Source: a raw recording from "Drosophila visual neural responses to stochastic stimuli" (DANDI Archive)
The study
The authors image neurons of the motion-detection circuit in the optic lobe of living fruit flies by two-photon microscopy while the flies view visual stimuli. They alter ion channel expression in single cell types to ask how the timing of excitatory and inhibitory inputs sets the speed tuning of direction-selective T4 (light edge) and T5 (dark edge) cells.

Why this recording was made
It is one of many. Going by its label, this female fly is a genetic control carrying the slo overexpression transgene with no target cell type, for comparison with manipulated flies. T4 and T5 express GCaMP6f (brighter when calcium rises; 930 nm excitation). Left panel: fluorescence. Right panel: dF/F against each pixel's 25th percentile in the clip, black -26.2% to white +331.9%. The clip covers 0 to 59.69 s, the start of a much longer session (raw frames 1-780 of 12762), 4 raw frames averaged per movie frame, about 0.31 s apart if the stated 13 Hz is right (the series header says 3 Hz). Scale unknown. The session included random gratings, but what was shown during this clip is not stored. Frames appear already motion-corrected, so black margins and jumps may occur; horizontal stripes or uniform flicker are probably stray stimulus light. Nobody chose the clip for its content; it may be uneventful.

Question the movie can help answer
Does calcium in the labelled T4 and T5 cells change during the clip, and if so where, when and for how long?

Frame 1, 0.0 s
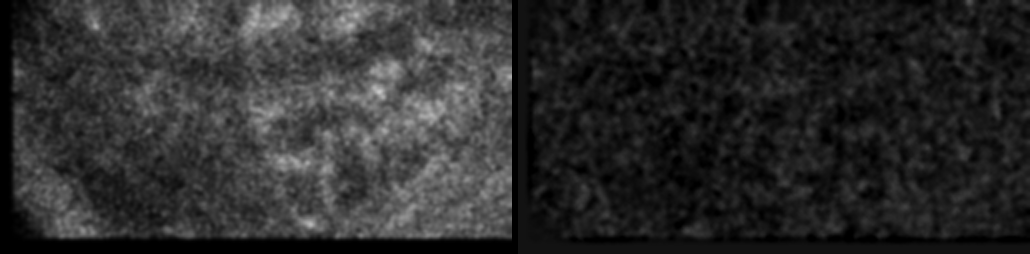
T4 and T5 cells are the first strongly direction-selective neurons in the fly's motion pathway. From other work, T4 dendrites collect input in the innermost medulla layer (including Mi1, Tm3, Mi9 and Mi4) and T5 dendrites in the first lobula layer (including Tm1, Tm2, Tm4 and Tm9). Excitation and inhibition from neighbouring points in visual space arrive with different delays, so one direction of motion depolarizes the cell best and opens voltage-gated calcium channels. Axons then carry the signal to four lobula plate layers, one per preferred direction. The wider study changes these delays through ion channels such as slo, a calcium-activated potassium channel. This fly carries the transgene with no target cell type, so its circuit should work roughly normally.

At this moment the labelled cells look close to their resting calcium. GCaMP6f outlines a patchy neuropil, with brighter clumps that are probably bundled T4/T5 processes or terminals, although the frame does not settle which layer they belong to. That patchiness reflects how much indicator and membrane each spot holds as well as calcium. The dF/F signal is low and finely speckled throughout, including in the close-up, with no coherent active patch, which fits photon noise around baseline rather than a visual response.

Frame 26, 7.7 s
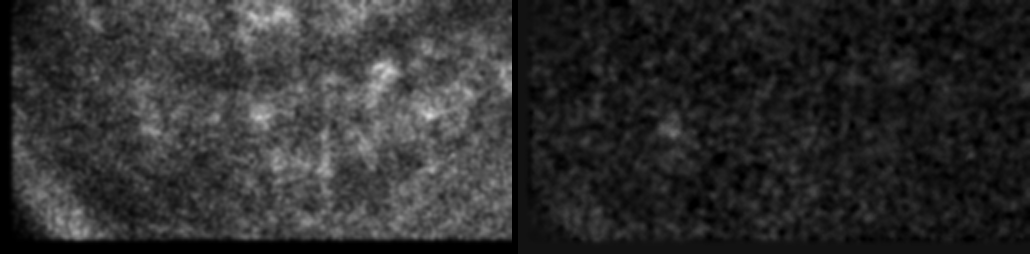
T4/T5 calcium stays near baseline for about the first 7 s, then a small group of processes begins to respond. At 7.7 s one compact patch, in the dimmer neuropil between the bright clumps and the labelled band at the tissue edge, rises about 35 percentage points above the rest of the field in dF/F, and the same spot brightens in raw GCaMP6f.

The whole field begins to lift at the same moment, by a similar amount in bright and dim tissue. Calcium should scale with the indicator present, so this even lift is probably stray light from a display that has just brightened. That makes visual drive more likely than spontaneous depolarization for the patch, and a confined signal suits cells that each view a small part of visual space. The edge band rises somewhat more than this background, so its processes may be taking up calcium too. The clumps keep their position and pattern, which argues against a shift of the brain. Whether the patch persists and decays at GCaMP6f's pace will help decide.

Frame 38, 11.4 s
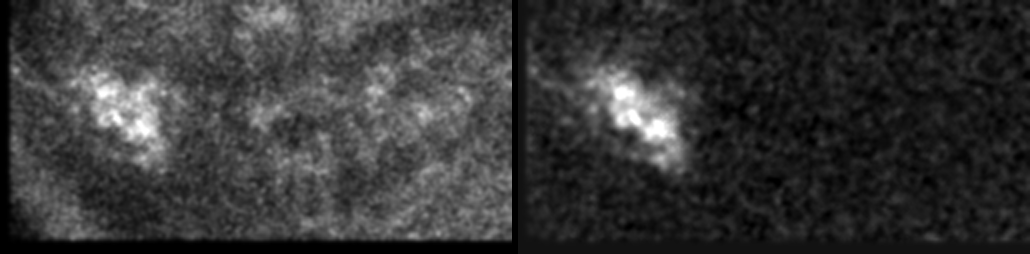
A local group of T4/T5 processes now floods with calcium while most of the neuropil stays at baseline, and the rise already has an order. The weak patch from 7.7 s lingers for about 3 s, spreading into a faint arch with a stem below it but never growing strong. At 11.1 s GCaMP6f jumps first in an oblique row of processes nearer the tissue edge, with a thin process running from it toward the edge. By 11.4 s the bright cluster has extended inward over the stem of the earlier patch, with dF/F near the top of its scale in several hot spots.

The onset is abrupt at each place, which fits calcium channels opening in neighbouring cells within a few tenths of a second of each other, and the hot spots are probably the most active terminals or branches. Because neighbouring T4/T5 cells view neighbouring points in space, a moving edge would recruit them in such a sequence, although two frames alone do not exclude spontaneous activity. A depth shift is a poor explanation: the other clumps hold their pattern and the edge band is dimmer than at 8.3 s. Stray light would not be this confined.

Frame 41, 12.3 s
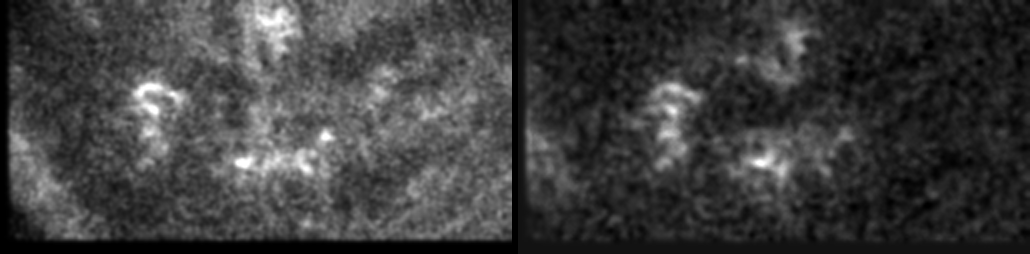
T4/T5 calcium now passes inward from one group of processes to the next, continuing the sequence that began nearer the tissue edge. By 11.7 s that outer row has fallen to about half, while a hooked set of processes with a stem on its inner side peaks and a neighbouring patch farther in begins to rise. The hook and stem have the outline of the weak patch seen before 11 s, so the same processes carried a weak load for about 3 s and then a strong one. The patch farther in is strong at 12.0 s, then shrinks to a few bright spots at 12.3 s as weaker signal appears beyond it, and the hook fades too. Each group stays bright for about a second or less, as expected if calcium entry is brief and GCaMP6f decay sets the tail.

Because T4/T5 neuropils map visual space, an edge sweeping across the eye's view would produce this sequence. T4/T5 activity also peaks near 12 s of the session in five other control flies, so a shared visual stimulus is much more likely than an internally generated wave. A separate clump across the neuropil also rises at 12.3 s, perhaps another layer or another part of the visual field.

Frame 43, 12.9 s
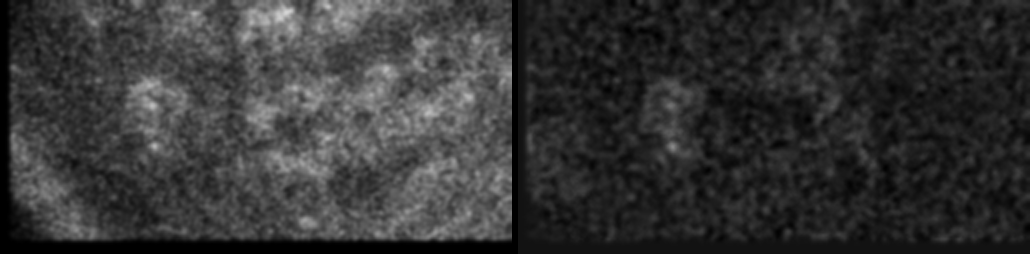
The T4/T5 response takes one last step inward and then ends. At 12.6 s the patch that was strong at 12.0 s has dimmed further, while weaker signal appears just beyond it. The clump across the neuropil also loses its first hot spots as new ones light up farther along. That two separate strips advance in roughly the same direction supports a single moving drive reaching two layers or two parts of the visual map.

By 12.9 s dF/F is near baseline almost everywhere. Depolarization has probably stopped, calcium channels have closed, and pumps and buffers are clearing calcium about as fast as GCaMP6f can report. The hooked processes were among the earlier ones active, yet they keep the clearest residue, so their calcium entry was probably larger or longer; they had also been weakly loaded for about 3 s before the wave arrived. The innermost neuropil never joined, perhaps because its cells view elsewhere or prefer another direction.

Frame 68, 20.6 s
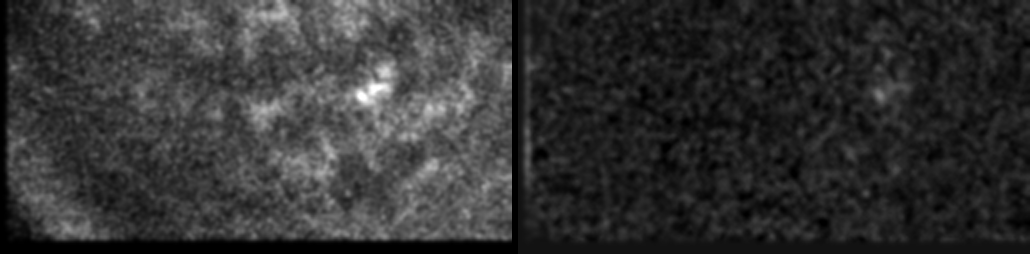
T4/T5 cells return to rest for about 6 s, then a much smaller group probably becomes active on the far side of the neuropil from the hooked processes. By 14.2 s the hooked processes have lost their dF/F residue, so the calcium left at 12.9 s cleared within about 1.3 s, compatible with GCaMP6f decay and no further sustained calcium entry. One bright clump then varies slightly, including at 18.2 s, without a clear dF/F signal.

Between 19.4 and 20.6 s, two or three adjoining spots in that clump brighten sharply, while dF/F there rises only modestly. The clump's resting fluorescence is already high, so the same added signal makes a smaller fractional change. Calcium has probably entered a few terminals or branches, perhaps of only one or a few cells. Neighbouring clumps largely keep their pattern, which argues against a large depth shift, though a small local one could contribute. A local visual input or spontaneous depolarization would both fit.

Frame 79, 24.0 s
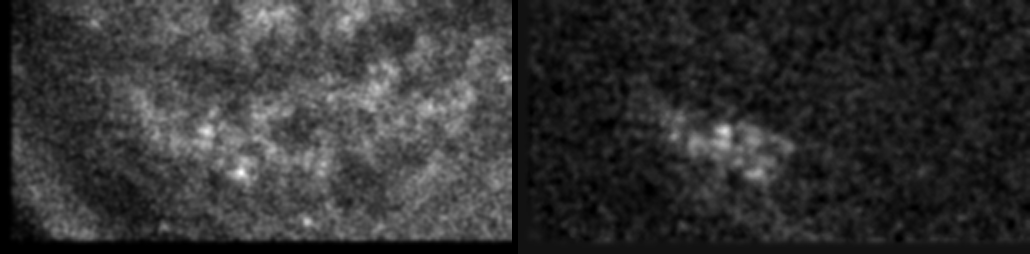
A second travelling wave of calcium now crosses T4/T5 processes, starting from quiet. The small event at 20.6 s was brief: its dF/F is weak at 21.2 s and gone by 21.5 s, as expected if a short calcium entry was followed by clearance. The neuropil then stays at baseline through 22.8 s.

At 23.1 s a faint spot appears in the outermost part of the dim neuropil, together with a thin strip of processes running obliquely. By 23.4 s a stronger patch has risen inward of that spot, facing the edge band, and the strip is clear. By 24.0 s that patch has mostly faded, and a stronger, granular cluster farther in has taken over, its hot spots probably terminals or branches with the largest calcium entry. The hook-and-stem outline of the first wave does not reappear, so the two waves use at least partly different processes.

This repeats the inward order of the 11–13 s event. Activity rises near 24 s in five other control flies too, which favours a moving visual stimulus over an internal wave. The even stray light has been falling since about 21 s, whereas it stepped up before the first wave, so this could be a dark edge driving T5 cells, although the stimulus itself is not recorded.

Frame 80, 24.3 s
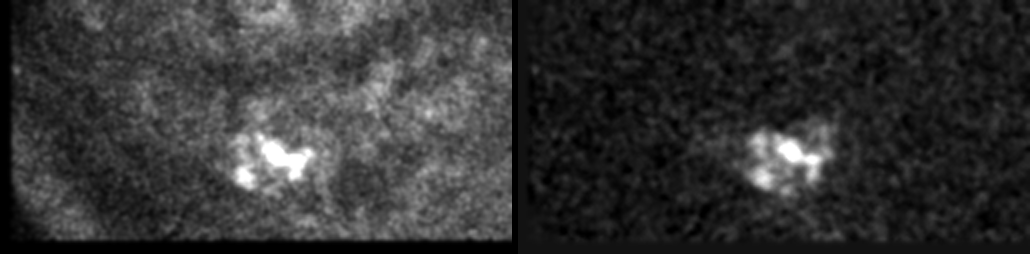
The calcium wave moves another step inward and intensifies, as T4/T5 processes that were only weakly active at its leading side become the strongest responders. A weak spot on the inner flank at 24.0 s now belongs to a branched core at the top of the dF/F scale and very bright in raw GCaMP6f, with less active patches around it and a faint fringe beyond. Meanwhile, the outer hot spot of 24.0 s drops nearly to baseline within one frame, so calcium entry there was probably brief and already ending.

This handover fits depolarization passing between cells with neighbouring receptive fields, as under a moving edge. The core may hold terminals from one or a few strongly driven cells, or several overlapping ones. GCaMP6f's cooperative calcium binding would exaggerate its lead over its neighbours. The weak signal near the oblique strip has faded without growing, so activity remains confined to one local group.

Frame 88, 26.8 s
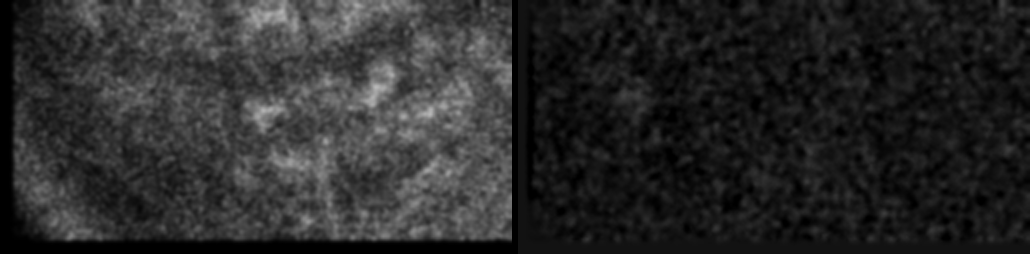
The second T4/T5 wave ends here, and calcium clears in roughly the order it arrived. At 24.6 s the outer patches of the cluster have dimmed most and the core has weakened, while the inner fringe roughly holds its level, as expected if its cells were recruited last. No processes farther inward then take over. By 25.2 s only a faint dF/F residue remains on the inner flank, and it is essentially gone by 26.5 s.

The core thus falls from the top of the scale to near baseline in under 1 s. Calcium channels have probably closed as depolarization ended, leaving pumps, buffers and GCaMP6f unbinding to shape the tail. The curved processes beneath the core regain their modest resting fluorescence, so the cells recovered without lasting calcium elevation.

At 26.8 s a faint dF/F patch appears in the dim neuropil closer to the edge band. It barely exceeds the speckle, so it could be noise or the start of another local response.

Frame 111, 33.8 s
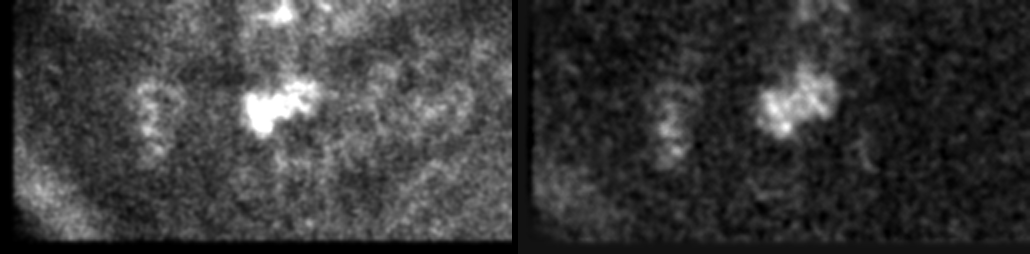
A large group of T4/T5 processes now fills with calcium, after two smaller bouts in the same hook and stem that took part in the first wave. The faint 26.8 s signal is gone by 27.4 s. The hook and its beaded stem then rise from about 28.5 s, peak at 29.2 s roughly 80% above the field, and sag to a low residue by 31.4 s. They rise again at 31.7 s, just as the even stray light starts to step up, peak near 33.2 s and remain active now. Two separate depolarizations fit this better than one slowly clearing event; the second follows the display's brightening, as the weak bout at 7.7 s did, whereas the first begins before it. The edge band rises alongside both bouts while the clumps keep their position and pattern, so its processes probably take up calcium too. A clump across the neuropil joins faintly at 32.9 s and has nearly faded by 33.2 s.

The larger cluster, farther inward, is still at baseline at 32.6 s. By 33.8 s GCaMP6f has surged there, with weaker dF/F in the clump beyond it and a thin process farther inward. The hook stays active across a quieter gap, so the cluster's surge could be the first step of a moving drive or a separate coactivation.

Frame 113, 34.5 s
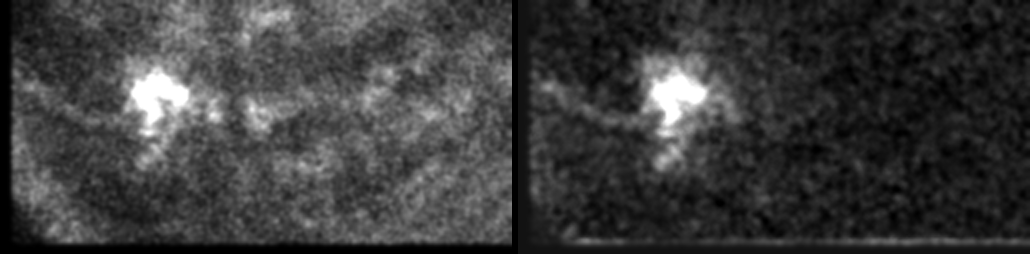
T4/T5 calcium now travels outward, toward the edge band, opposite to the inward order of the two earlier waves. At 34.2 s the large cluster has lost its inner part while its outer part stays active, and new spots light up in the gap between it and the hook and stem. By 34.5 s the cluster is near baseline in dF/F, and the hook, already weakly loaded, saturates the display together with processes around it. The old cluster's resting spots remain visible in place, so this is a handover between processes, not tissue shift.

The hook also took part in the inward wave at 11.7 s, so it probably holds branches of cells with different preferred directions rather than one direction-selective group. The hook's modest bouts before this moment may be a separate, weaker drive. Reversal would suit a stimulus that changes direction: in five other control flies the activity near 34 s likewise ends up moving opposite to the activity near 12 s, so an internal event taking another path is unlikely.

A thin process running from the core toward the tissue edge also brightens, so calcium probably rises along a neurite of a strongly driven cell.

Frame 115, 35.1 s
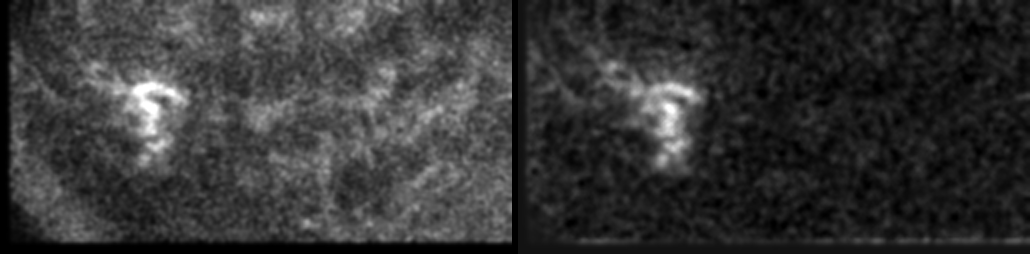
The T4/T5 response takes one more step outward and then begins to clear. At 34.8 s the weak shoulder on the core's inner side has gone, while the core itself stays saturated, spreads toward the edge band and recruits more of the beaded chain below. A weaker patch also appears on its outer flank. By 35.1 s the core has dropped sharply, leaving an arched branch and a beaded stem, with the outer patch still active. Calcium entry has probably ended in most core cells, and the remaining signal marks the most strongly loaded branches or terminals.

The thin process toward the tissue edge fades from its 34.5 s path, and a line on a different path brightens at 34.8 s, then largely fades. Because the core stays in place, these are probably neurites of different cells recruited in turn, although a local tissue shift could contribute. That would fit a drive moving across neighbouring cells.

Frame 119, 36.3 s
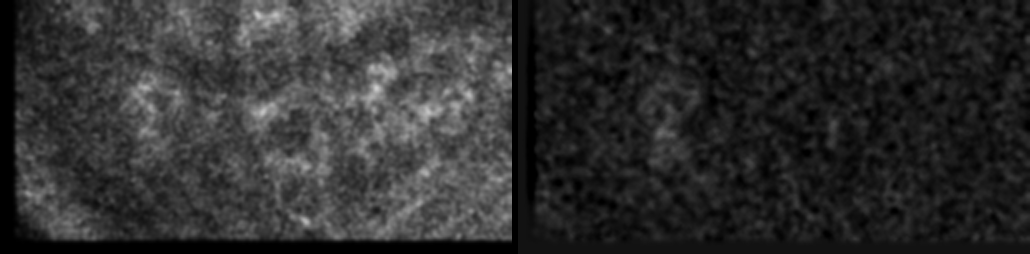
The outward wave stops here, and the T4/T5 processes it loaded clear their calcium with no new group taking over. The outer patch, the last to be recruited, is almost gone by 35.4 s, while the core's arched branch and stem fade more gradually and in place. They are dim by 36.0 s and leave only a faint dF/F residue at 36.3 s, mostly in the stem and beaded chain.

Clearance therefore does not follow the order of arrival, as it roughly did in the second wave. The outer processes probably took in little calcium, and GCaMP6f's cooperative binding would make a small load vanish quickly, although a slight depth shift could add to that abrupt loss. The core saturated the display for longer, so its buffers and pumps probably had more to remove. The smooth decline, by roughly a third every 0.3 s, argues against strong continued calcium entry. At 36.3 s the core still stands somewhat above its resting level, so recovery is close but not complete.

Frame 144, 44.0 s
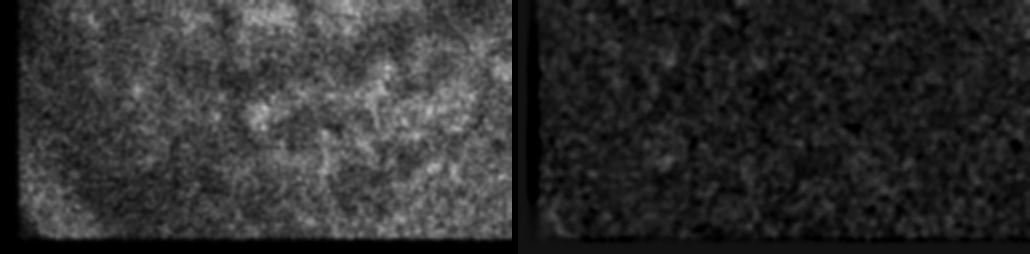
T4/T5 cells finish clearing calcium from the outward wave, then stay mostly quiet for the remainder of this interval. By 37.5 s the residue in the stem and beaded chain has sunk almost into the speckle, so the tail ended within about 1.2 s.

The silence is not complete. At 40.6–40.9 s a small clump on the far side of the neuropil rises, with a few raw GCaMP6f spots brightening in the same place; it falls back and returns faintly at 41.8 and 43.1 s. Calcium has probably entered a few terminals or branches there, in brief and repeated small loads. The other clumps largely hold their pattern, so neither this rise nor the quiet elsewhere is likely to come from cells leaving focus.

The even stray light stays raised throughout, so the display was probably lit while little moved in these cells' preferred directions within their receptive fields. From about 43.1 to 44.0 s a faint dF/F signal hovers in the stem. It follows the stem's place but barely exceeds noise, and such weak signals have previously either vanished or preceded stronger activity, so it cannot yet be called a clear response.

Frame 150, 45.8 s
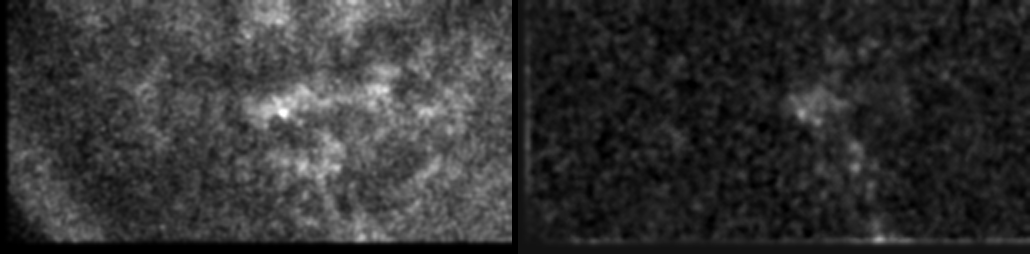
T4/T5 cells stay near rest for about another 1.5 s, then a linear group of processes takes up calcium almost at once. The faint stem signal fades by 44.9 s without growing; because it keeps to the stem's outline, a very weak input is somewhat more likely than noise. A similarly faint one at 45.5 s also fails to build, and dF/F otherwise shows no coherent activity.

At 45.8 s, GCaMP6f jumps in a mid-neuropil clump and along a broken string of spots running obliquely away from it. No order is visible within one frame, unlike the stepwise waves. An elongated edge could drive such a row of retinotopic neighbours together, but the spots could also be branches of fewer cells. Activity is also high between 45 and 47 s in five other control flies, so a shared visual stimulus is the likely driver. dF/F stays moderate, partly because the clump's resting fluorescence is already high. The other clumps largely keep their pattern, so a depth shift is unlikely to explain the whole rise, though the outermost spot lies at the motion-corrected margin and is less certain.

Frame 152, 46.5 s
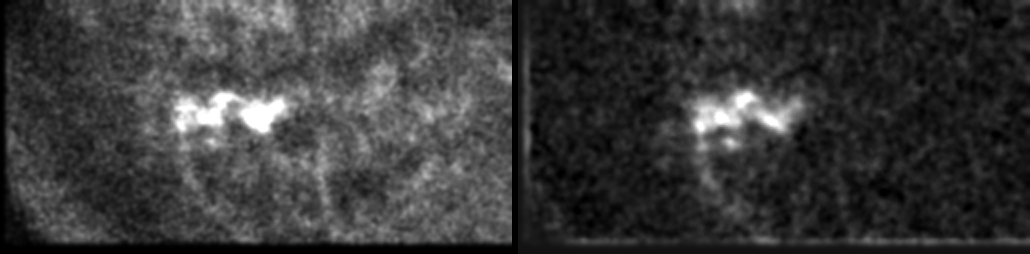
T4/T5 calcium builds into a fourth travelling wave, again moving outward toward the edge band as at 34–35 s. By 46.2 s the mid-neuropil clump that was moderately active at 45.8 s has surged, and a zigzag of processes on its outer side has joined it. By 46.5 s its inner arm is fading while the outer end is near the top of the dF/F scale, with a separate spot lighting up beside it. The stepwise handover fits a moving drive recruiting retinotopic neighbours. In five other control flies activity at this time also runs opposite to that near 12 s, so an accidental or purely internal order is unlikely.

The oblique string falls to near baseline by 46.2 s while the clump intensifies, so it probably had a small, brief calcium load, and the two were not one group sharing sustained drive.

A thin curved process from the newly active outer end also rises in dF/F, so calcium probably increases along a neurite of a strongly driven cell, as seen at 34.5 s.

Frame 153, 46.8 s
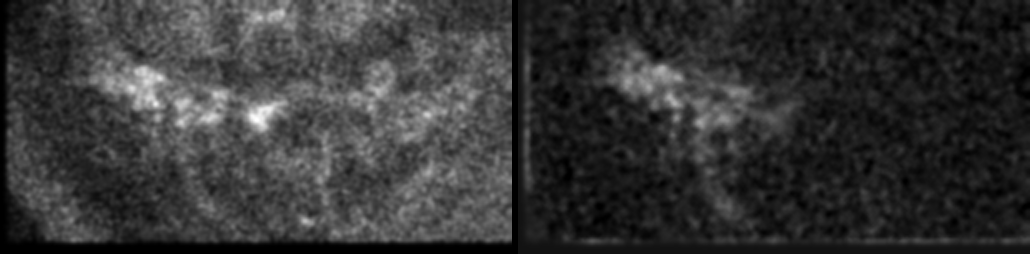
The fourth T4/T5 wave takes another step outward, but calcium now spreads more widely and weakly. Processes on the outer side of the 46.5 s zigzag, near baseline one frame ago, form a granular band toward the edge band, with moderate dF/F and a clear GCaMP6f rise. Their drive may be weaker, or shared among more cells with smaller calcium loads. The band crosses the region of the hook and stem without showing their arch-and-stem outline, so, as in the 24 s wave, this stimulus recruits at least partly different processes from the waves at 11 and 34 s.

Behind this front, the zigzag's brightest part drops from about 230% to about 80% above the field within 0.3 s, leaving a dim, patchy residue, so most of its calcium entry has probably ended. The core of the 24 s wave dimmed at a similar pace, so no tissue shift is needed to explain it. The inner clump stays bright in raw fluorescence with little dF/F, largely because of its high resting signal.

The thin curved process keeps a faint signal on the same path, so its calcium outlasts the sharp fall in the adjoining hot spots.

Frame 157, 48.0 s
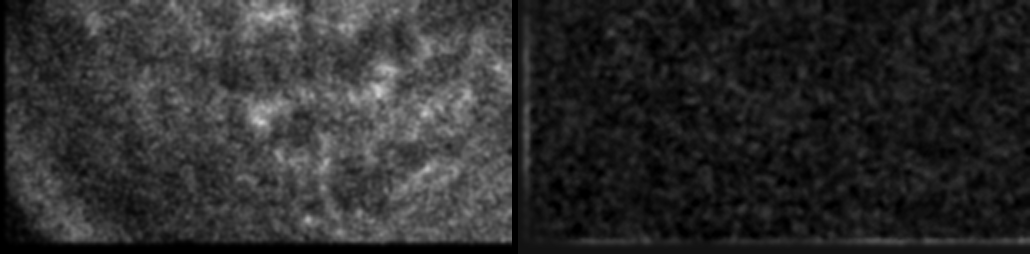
The fourth T4/T5 wave takes a last step outward, then ends faster than the previous outward wave. By 47.1 s the broad band of 46.8 s has narrowed to a compact arched group at its outer end, with a new lobe beside it. Signal there is stronger than the earlier diffuse band, so a few branches or terminals probably received the last strong calcium entry. The zigzag and thin curved process have lost most of their dF/F by then.

No group takes over. The arch collapses to a faint residue by 47.4 s and is at baseline by 47.7 s, as expected once channels close and a brief calcium load is cleared. A weak residue around the zigzag holds about level from 47.1 to 47.4 s before it also clears.

The even stray light starts to fall during this wave, as it did around the 24 s wave, so the display was probably darkening. That would suit a dark edge driving T5 cells, although the stimulus is not recorded. The inner clump settles to a lower raw GCaMP6f level by 48.0 s, partly because leftover calcium clears and partly because this background light drops.

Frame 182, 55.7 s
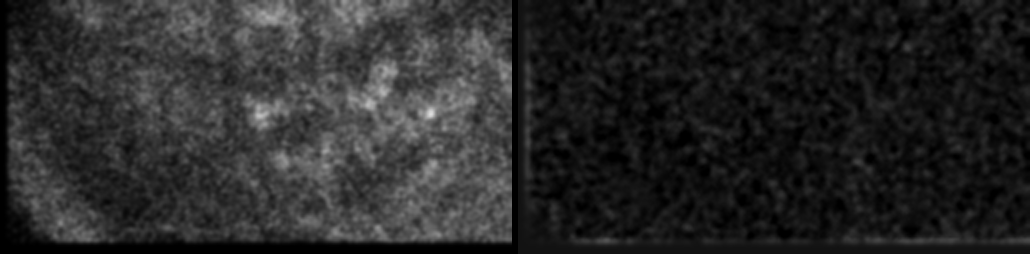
T4/T5 cells stay close to rest for the whole interval, with only faint local activity in the almost 8 s after the fourth wave. The edge band rises by about 20% at 53.5–53.8 s, and the stem and lower hook rise weakly just after it, clearest at 54.2 s and gone by 55.1 s. Both are small but exceed the frame-to-frame scatter, and the hook and edge band have been active together before, so a weak shared input is plausible. No calcium residue builds up from the earlier bouts, which suggests that these cells recovered fully and keep little sustained calcium entry between drives.

The field also dims evenly up to about 51 s, which fits the display darkening rather than a fall in calcium. A small spot in the inner clumps is bright at 50.5 s and again at 55.7 s, and a thin oblique process comes and goes; without a coherent dF/F rise, photon noise or small depth movements explain these better than activity.

Strong bouts began near 11, 23, 34 and 46 s. In five other control flies strong activity falls near the same times, so a timed visual stimulus is a far better explanation than irregular internal activity, even though the stimulus record is missing.

